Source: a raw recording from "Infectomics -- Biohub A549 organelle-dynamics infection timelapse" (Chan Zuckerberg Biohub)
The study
Live human lung adenocarcinoma cells (A549) carrying a fluorescent organelle reporter and a viral-infection sensor are filmed by light-sheet and label-free microscopy, with or without flavivirus. With this marker, the archive has nine fields of an uninfected well (A1) and nine of a Zika virus well (B1, MOI 5).

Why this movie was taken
It is one field of the uninfected control, with no virus or vehicle added, for comparison with the Zika well. It was not chosen for any event. Top: fluorescence, green = SEC61B (endoplasmic reticulum), magenta = mCherry infection sensor. From general knowledge, not the record, such sensors are anchored in the endoplasmic reticulum and move into the nucleus when cut by the viral protease. Bottom: label-free phase, same field, one plane. 55 frames, 30 min apart, about 3 to 30 h after the other wells were infected; 0.186 µm per pixel. Fluorescence is a projection that may not span the whole cell depth, at gamma 0.7 and fixed contrast; bright parts can saturate. Bleaching, drift and focus are uncorrected. Fields of a well may overlap.

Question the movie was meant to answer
Without virus, how do cell shape, behaviour, the endoplasmic reticulum signal and the sensor's brightness and location behave over this period?

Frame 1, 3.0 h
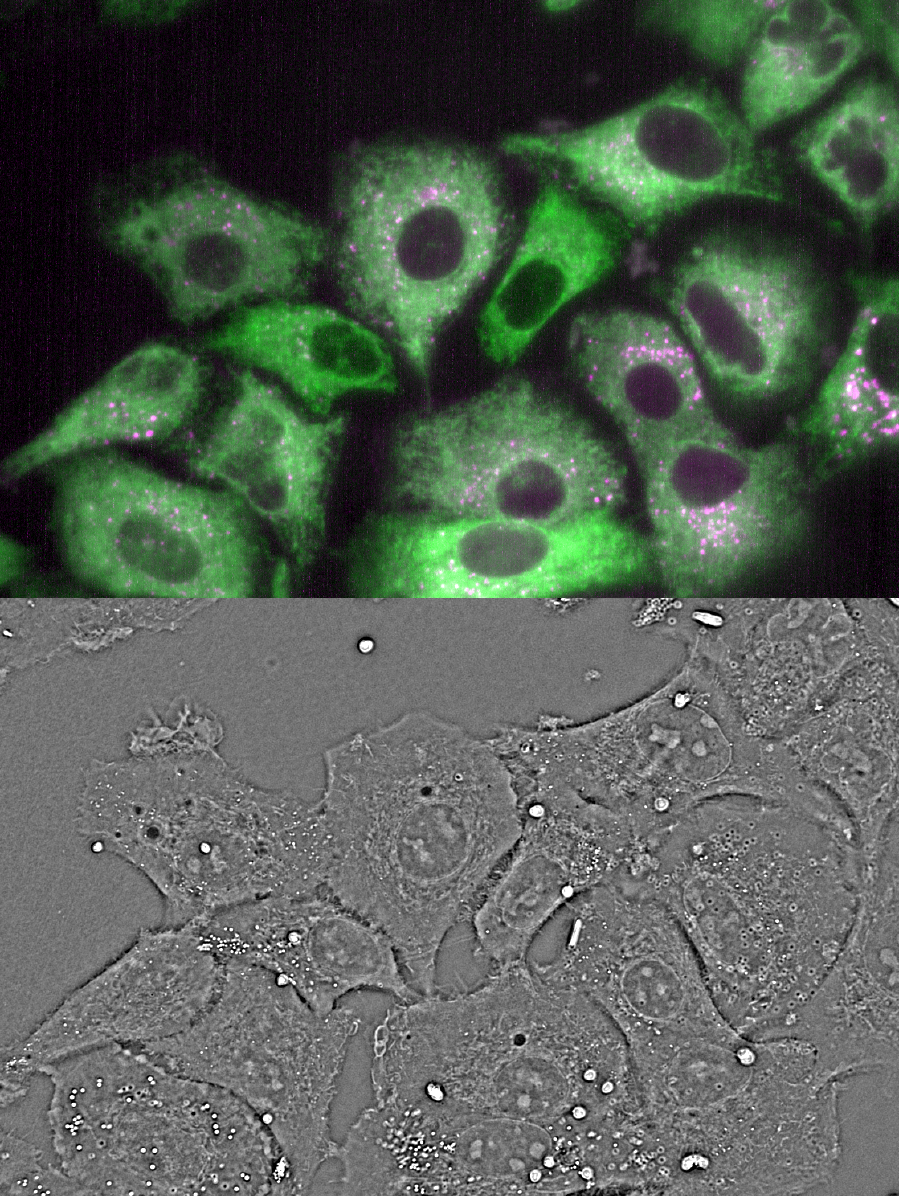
These A549 cells, an epithelial lung tumour line, form a subconfluent sheet bordering open substrate, and they appear alive and well spread. SEC61B, a subunit of the channel that passes new proteins into the endoplasmic reticulum (ER), marks an ER that fills each cytoplasm, is densest around the nucleus, thins to a lacy edge and leaves the nuclei dark. Its brightness differs severalfold between neighbours, probably through unequal reporter expression as well as cell thickness.

The sensor should stay tethered to ER membrane until a flavivirus protease cuts it and frees mCherry to enter the nucleus. With no virus here, the film tests how stable that uncut state is. Already the sensor is not purely reticular: it overlaps the ER diffusely and also collects in puncta, often clustered beside the nucleus. These are probably lysosomes or autophagic bodies, where mCherry resists degradation, though no marker confirms it. Many nuclei already hold sensor at roughly 0.4-0.7 of the surrounding cytoplasm's level, against about 0.2-0.4 for SEC61B, while the SEC61B-bright, sensor-poor cells have almost none. Out-of-focus ER can explain part of this, slight leakage of free mCherry the rest, so nuclear signal does not start at zero.

Phase shows nucleoli and refractile granules, probably lipid droplets or other vesicles, in varying numbers. The cell at the free edge also has a few dark vacuoles, the largest about 2 µm across and SEC61B-poor. Two cells near the sheet's upper corner have lobed nuclei, irregularity common in tumour lines. No cell is clearly in mitosis.

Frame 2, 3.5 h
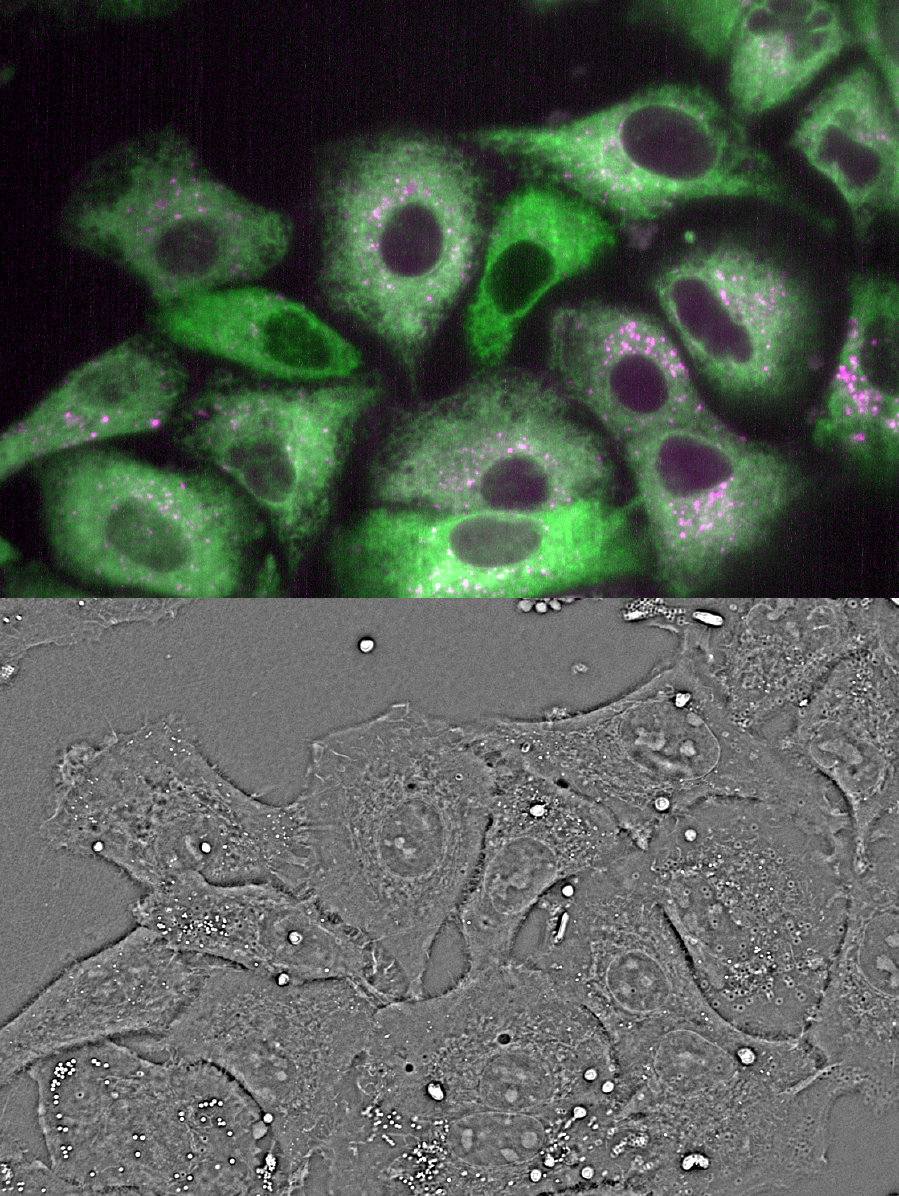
The cells at the free edge are crawling, with no sign of mitosis or rounding. Beyond a shift of about 3 µm shared by all the cells, probably stage drift, the bright spindle-shaped cell moved a further 6 µm or so along the sheet's border. The edge cell above it flattened its ruffled fold into a broad lamella reaching into open space, while its opposite end drew in and rounded. This fits actin-driven protrusion with rear retraction, though actin is not labelled. SEC61B-marked ER already extends into the new lamella, so the network remodels with cell shape within 30 min. The cell below the migrating one spread toward the space it left, and its nucleus now looks indented, so irregular nuclei are not confined to the upper corner.

Sensor puncta were rearranged, most clearly around the nucleus of the central cell, as expected for mobile vesicles. Nuclear sensor signal did not clearly rise in any cell: moving and reshaping the ER did not mimic cleavage.

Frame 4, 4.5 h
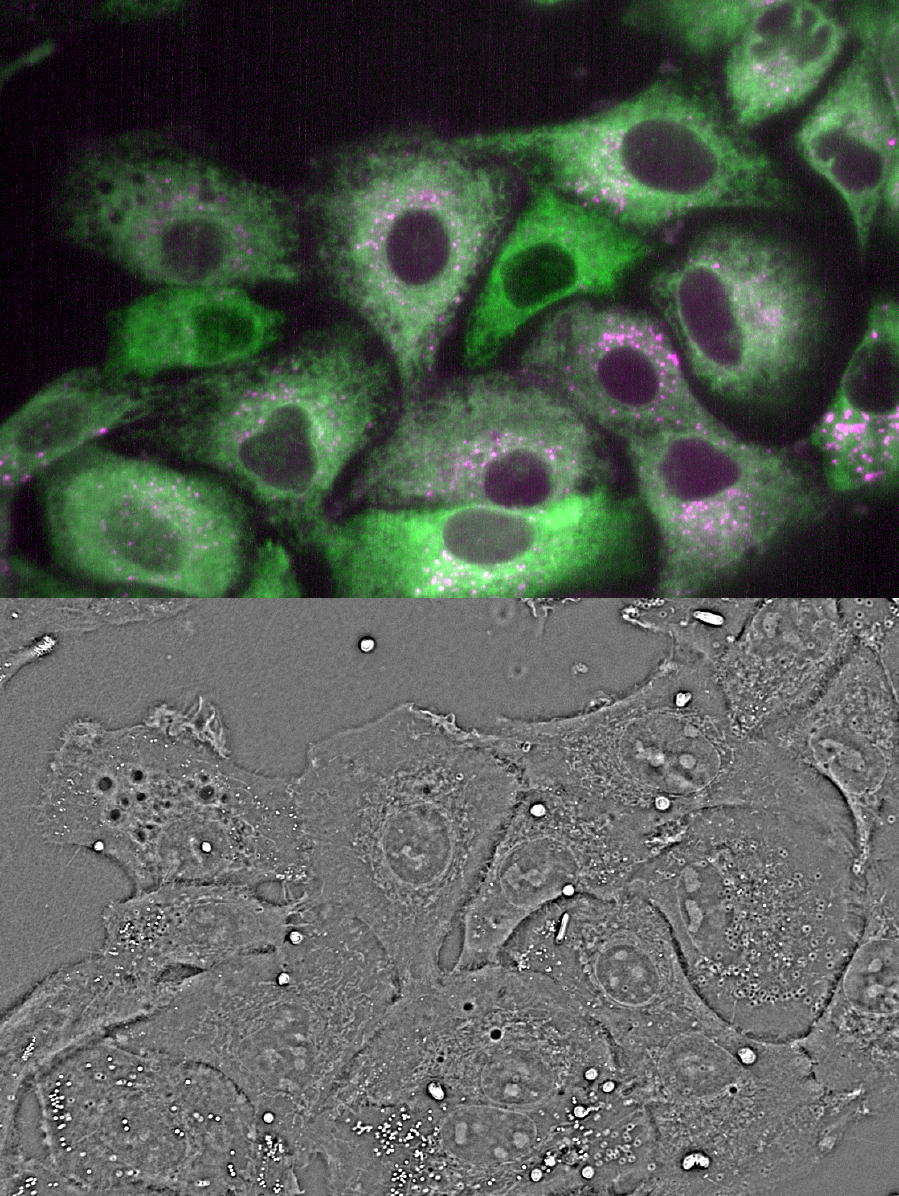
The edge cell nearest open space is filling with fluid vacuoles, probably macropinosomes: folded membrane that closes over and swallows medium. Only a few were present at 3.0-4.0 h. By 4.5 h there are about a dozen, up to 2-3 µm across, dark in phase as dilute fluid would be, while tall ruffles rise on its free margin. SEC61B is excluded from the larger ones without an obvious bright rim, which argues against swollen ER, though swollen endosomes remain possible. A549 carries mutant KRAS and takes up more fluid-phase dextran than a KRAS wild-type lung line (PMC6265907). Zika can cause ER-derived vacuoles (PMC6971992), so vacuoles in phase alone would not indicate infection.

The bright spindle-shaped cell kept crawling outward, its nucleus advancing about 14 µm in an hour. Its rear advanced more than its front, so it shortened. The cell below spread lacy ER into the vacated space, and its nucleus became broader and less indented, suggesting reversible deformation.

Sensor puncta shifted around nuclei, but no nucleus clearly gained signal.

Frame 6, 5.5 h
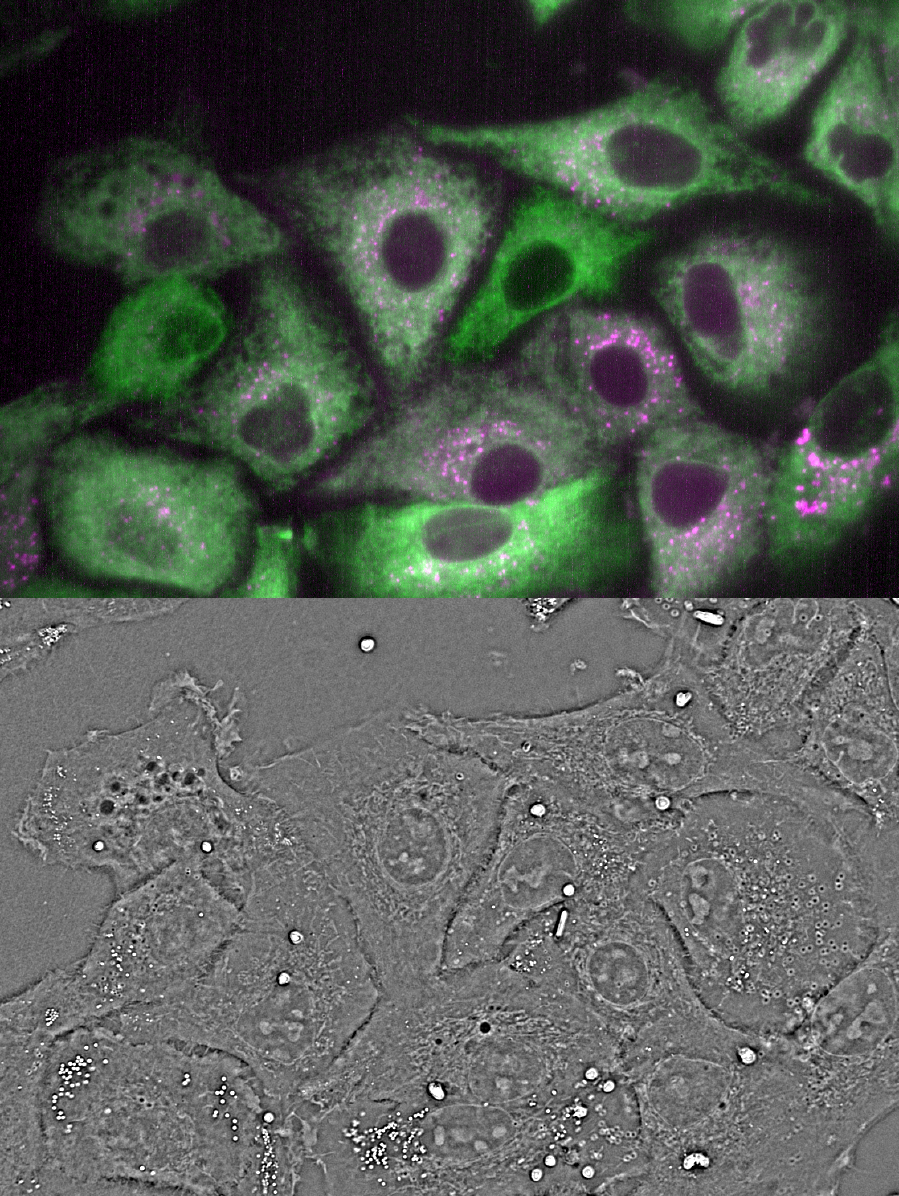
The cells at the edge are trading territory rather than all moving outward. The bright crawling cell swung from a horizontal spindle into a compact, tilted shape as its rear let go and its nucleus advanced about 8 µm. The cell below pushed SEC61B-marked ER about 9 µm up into the vacated gap, while the central cell spread a lamella toward the vacuolated cell. Closing the gap probably combines adhesion release with actin-driven spreading, so the ER is redistributed rather than damaged.

The vacuolated cell still ruffles, and its vacuoles now gather in a band beside the nucleus. That fits macropinosomes carried inward, though without a fluid tracer individual vacuoles cannot be followed.

At the opposite border, a sensor-rich cell moved inward, and its puncta form larger clumps, perhaps by fusion or clustering of lysosome-like bodies. Its nucleus remains dark, and no other nucleus clearly gains sensor: clumping and migration can occur without a cleavage-like signal.

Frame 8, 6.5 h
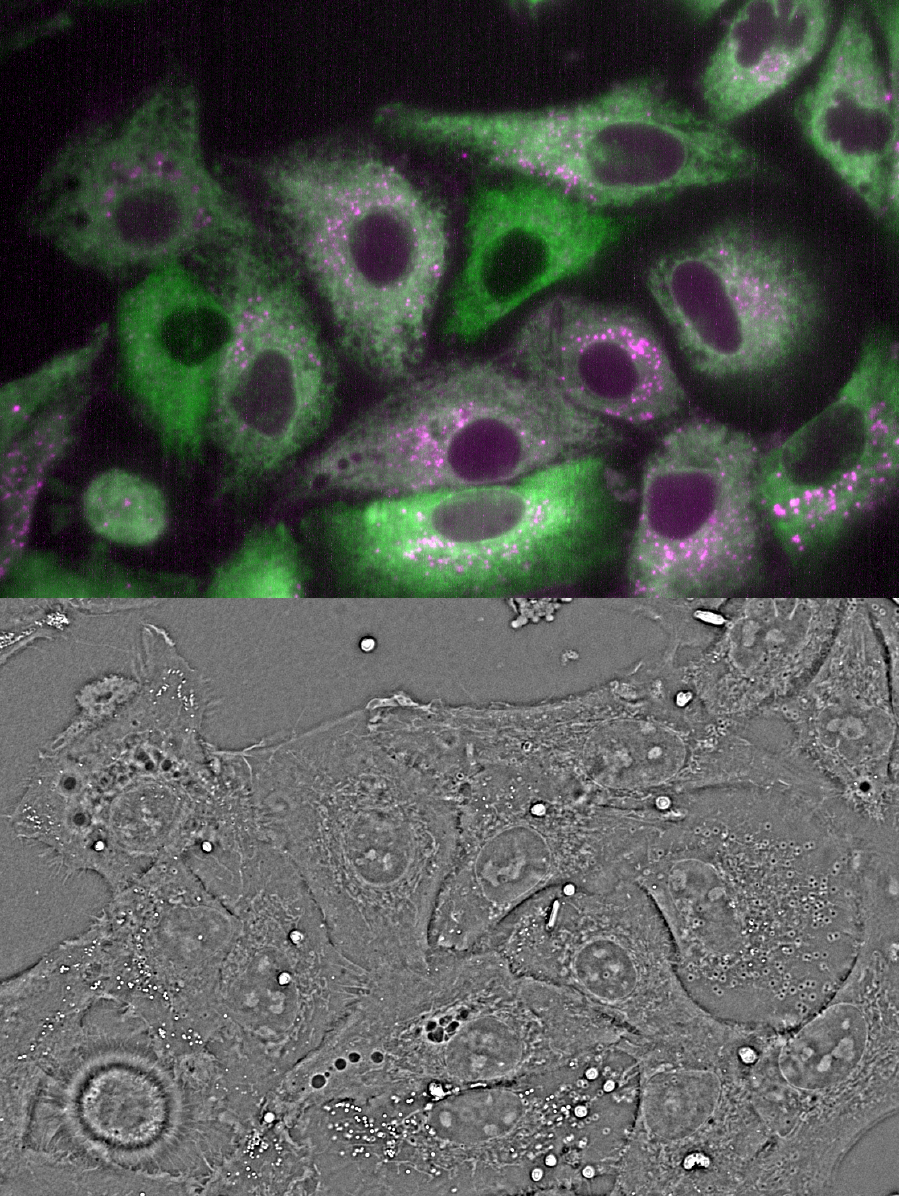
The large cell in the lower corner has rounded up, probably to enter mitosis. It is still spread about 30 µm wide at 6.0 h, but by 6.5 h it is a ball about 13-15 µm across, ringed in phase by radial threads that look like retraction fibres. In dividing cells, adhesion release, cortical actomyosin tension and swelling pressure drive such rounding. SEC61B now fills the ball without a clear nuclear gap, but chromosomes are not resolved. Early death or detachment remains possible until it divides or respreads. The bright neighbour extends toward the vacated side.

A second cell, just below centre, gains vacuoles beside its nucleus and along its tapering end. SEC61B is excluded from the tail vacuoles, as in the edge cell, so vacuolation without virus is not unique to that cell.

The sensor-rich cell's clumps have separated into smaller puncta, favouring reversible clustering over fusion. No interphase nucleus clearly gains sensor.

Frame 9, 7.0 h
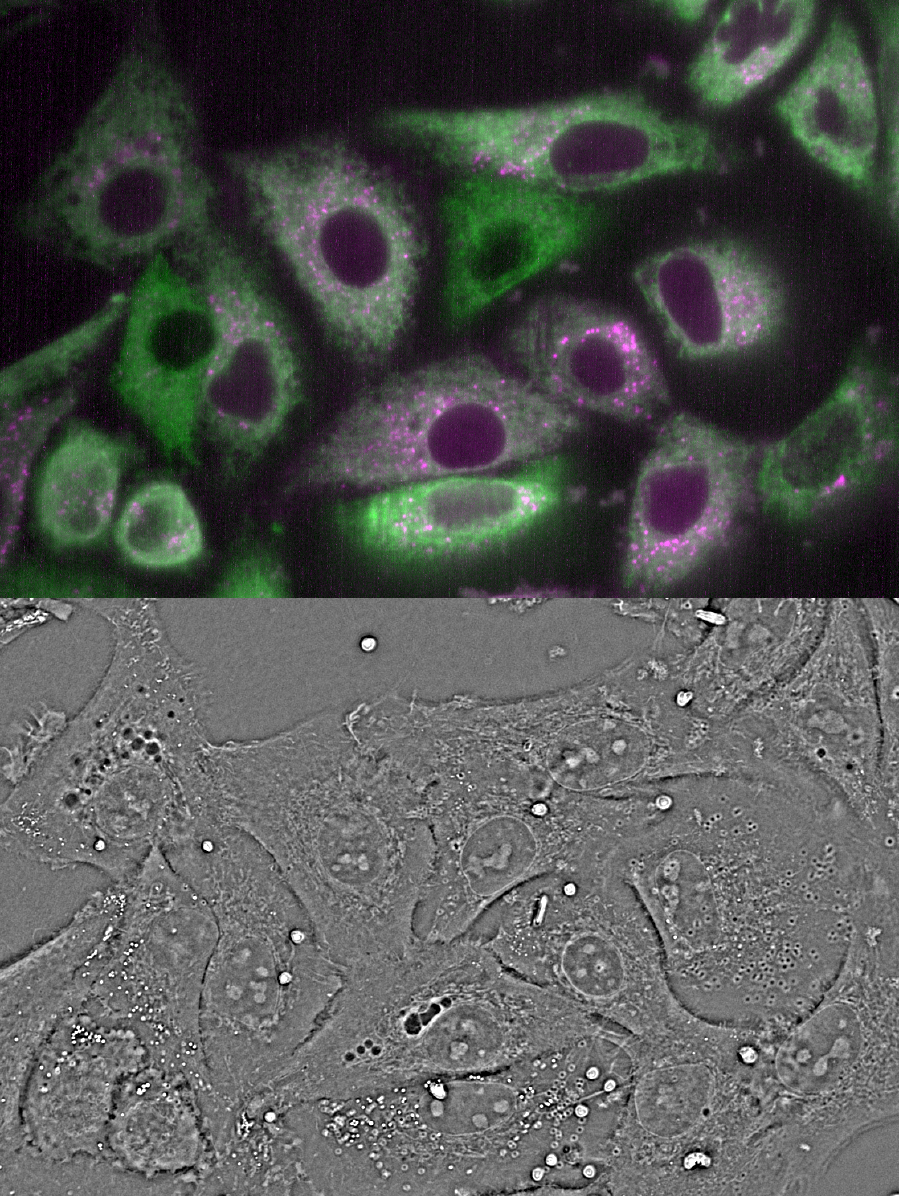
The rounded cell has divided: two daughters now sit side by side in its place, respreading at different rates, which settles the earlier doubt about death or detachment. In each, SEC61B forms a rim around a dimmer centre, as expected if ER is re-enclosing a newly formed nucleus, although chromatin is unlabelled. Both daughters carry sensor puncta, so these bodies were partitioned between them.

In the second vacuolated cell, the cluster beside the nucleus now forms fewer, larger and irregular vacuoles, suggesting fusion, while its tail vacuoles lie closer to the nucleus, consistent with inward transport. The edge cell extends further into open space, with SEC61B-marked ER following.

Many nuclei look more sensor-tinted at once, but their sensor level is unchanged to within about a tenth. What fell is SEC61B over them, by up to about 40%, as ER footprints shrank inside broad phase outlines. A higher fluorescence plane, missing thin margins and overlying ER, would unmask sensor already in the nuclei; neither cleavage nor ER collapse is needed.

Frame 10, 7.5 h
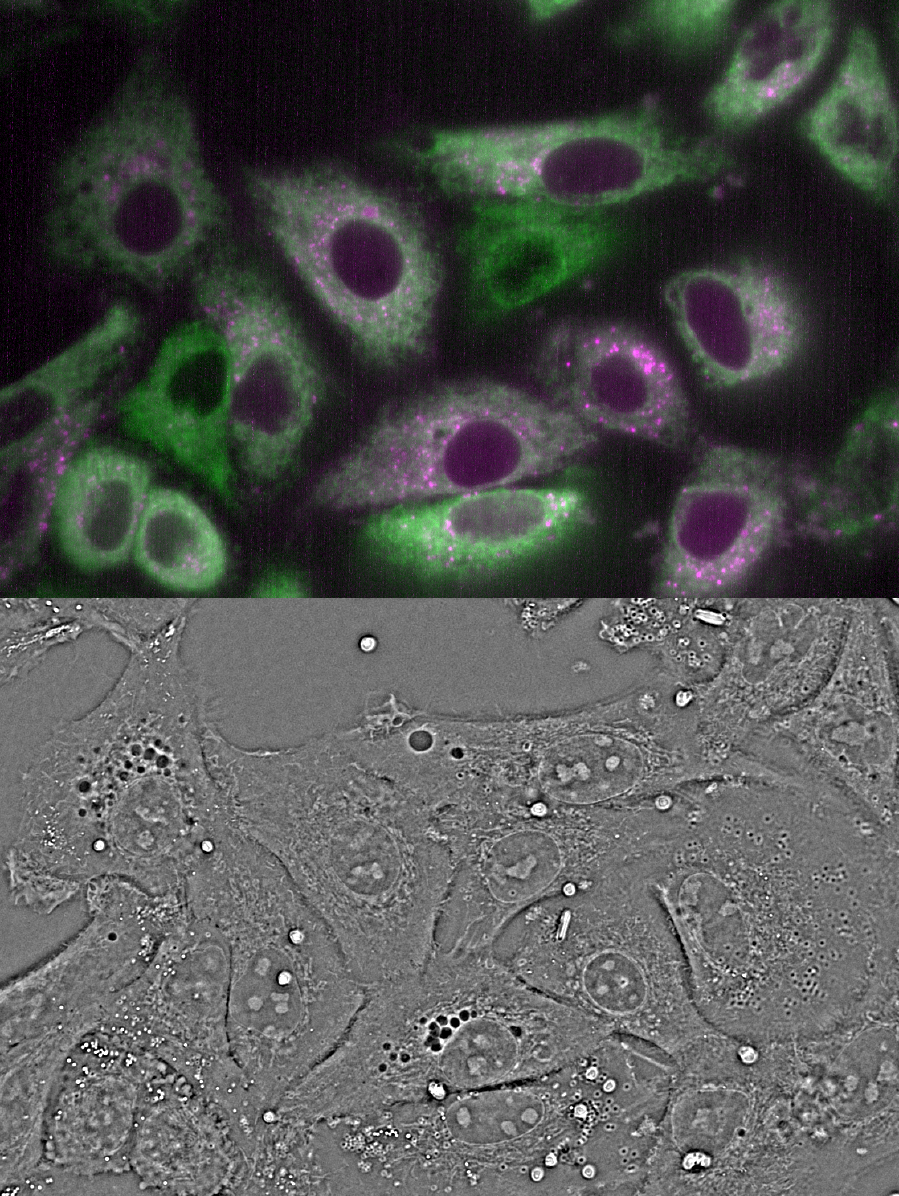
Both daughter cells are moving into interphase. Each now has a clear oval, SEC61B-poor nucleus with a sharp rim, as expected once ER membrane closes into a nuclear envelope and the nucleus expands. They remain pressed together, and neither nucleus has kept conspicuous sensor after division.

A third cell now joins the vacuolation: a vacuole nearly 4 µm across, with a smaller one nearby, has appeared just behind a ruffle on the sheet's free margin. That position strengthens the macropinocytosis reading, although closure was not captured and SEC61B is too faint there to test ER exclusion. In the second vacuolated cell, the irregular vacuoles now appear as a cluster of separate round ones, so the fusion I suggested at 7.0 h is doubtful; tight packing or focus fits better.

Allowing for shared drift, the bright crawling cell's nucleus moved about 5 µm back toward the daughters, so its migration is not persistently outward. The widespread nuclear sensor tint persists without any one cell standing out.

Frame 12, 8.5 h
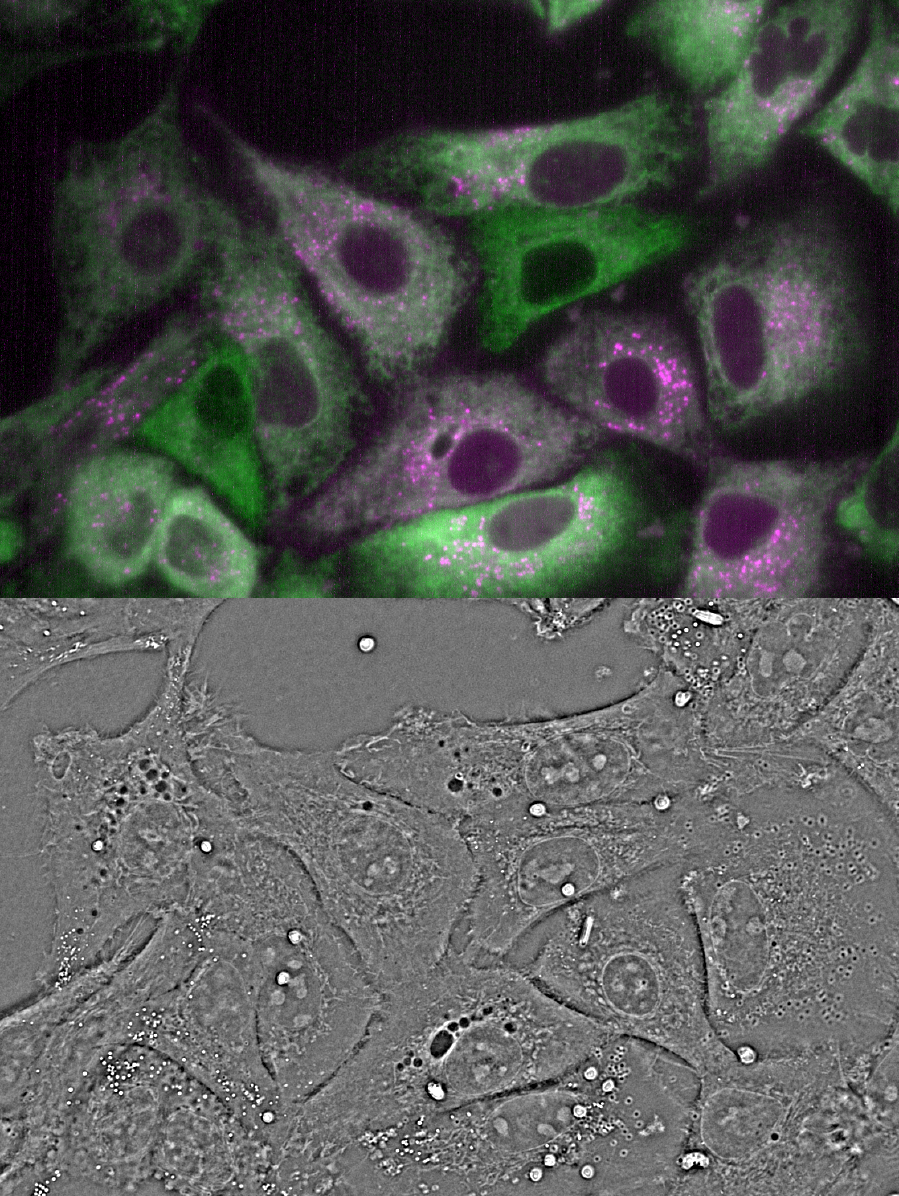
The second vacuolated cell now carries one vacuole about 4-5 µm long beside its nucleus, with only a row of small ones left from the tight cluster. The large vacuole was present by 8.0 h and appears as a SEC61B-poor hole, so fusion, which I doubted at 7.5 h, is again the likeliest explanation, though no merger was caught.

In the third vacuolated cell, the large vacuole behind the ruffle is gone. Two smaller ones lie several micrometres further in, with sensor puncta beside one. This suggests a macropinosome shrinking as it travels inward and perhaps meeting lysosomes, if they are the same vacuoles.

The edge cell spread down into the gap above its neighbour, and the daughters flattened further while staying together.

Lacy ER margins are visible again in many cells and several nuclei look less tinted. Their sensor has not dropped; SEC61B over them has partly returned, which supports a focal-plane change masking and unmasking a steady nuclear sensor level. No nucleus gained sensor in a cleavage-like way.

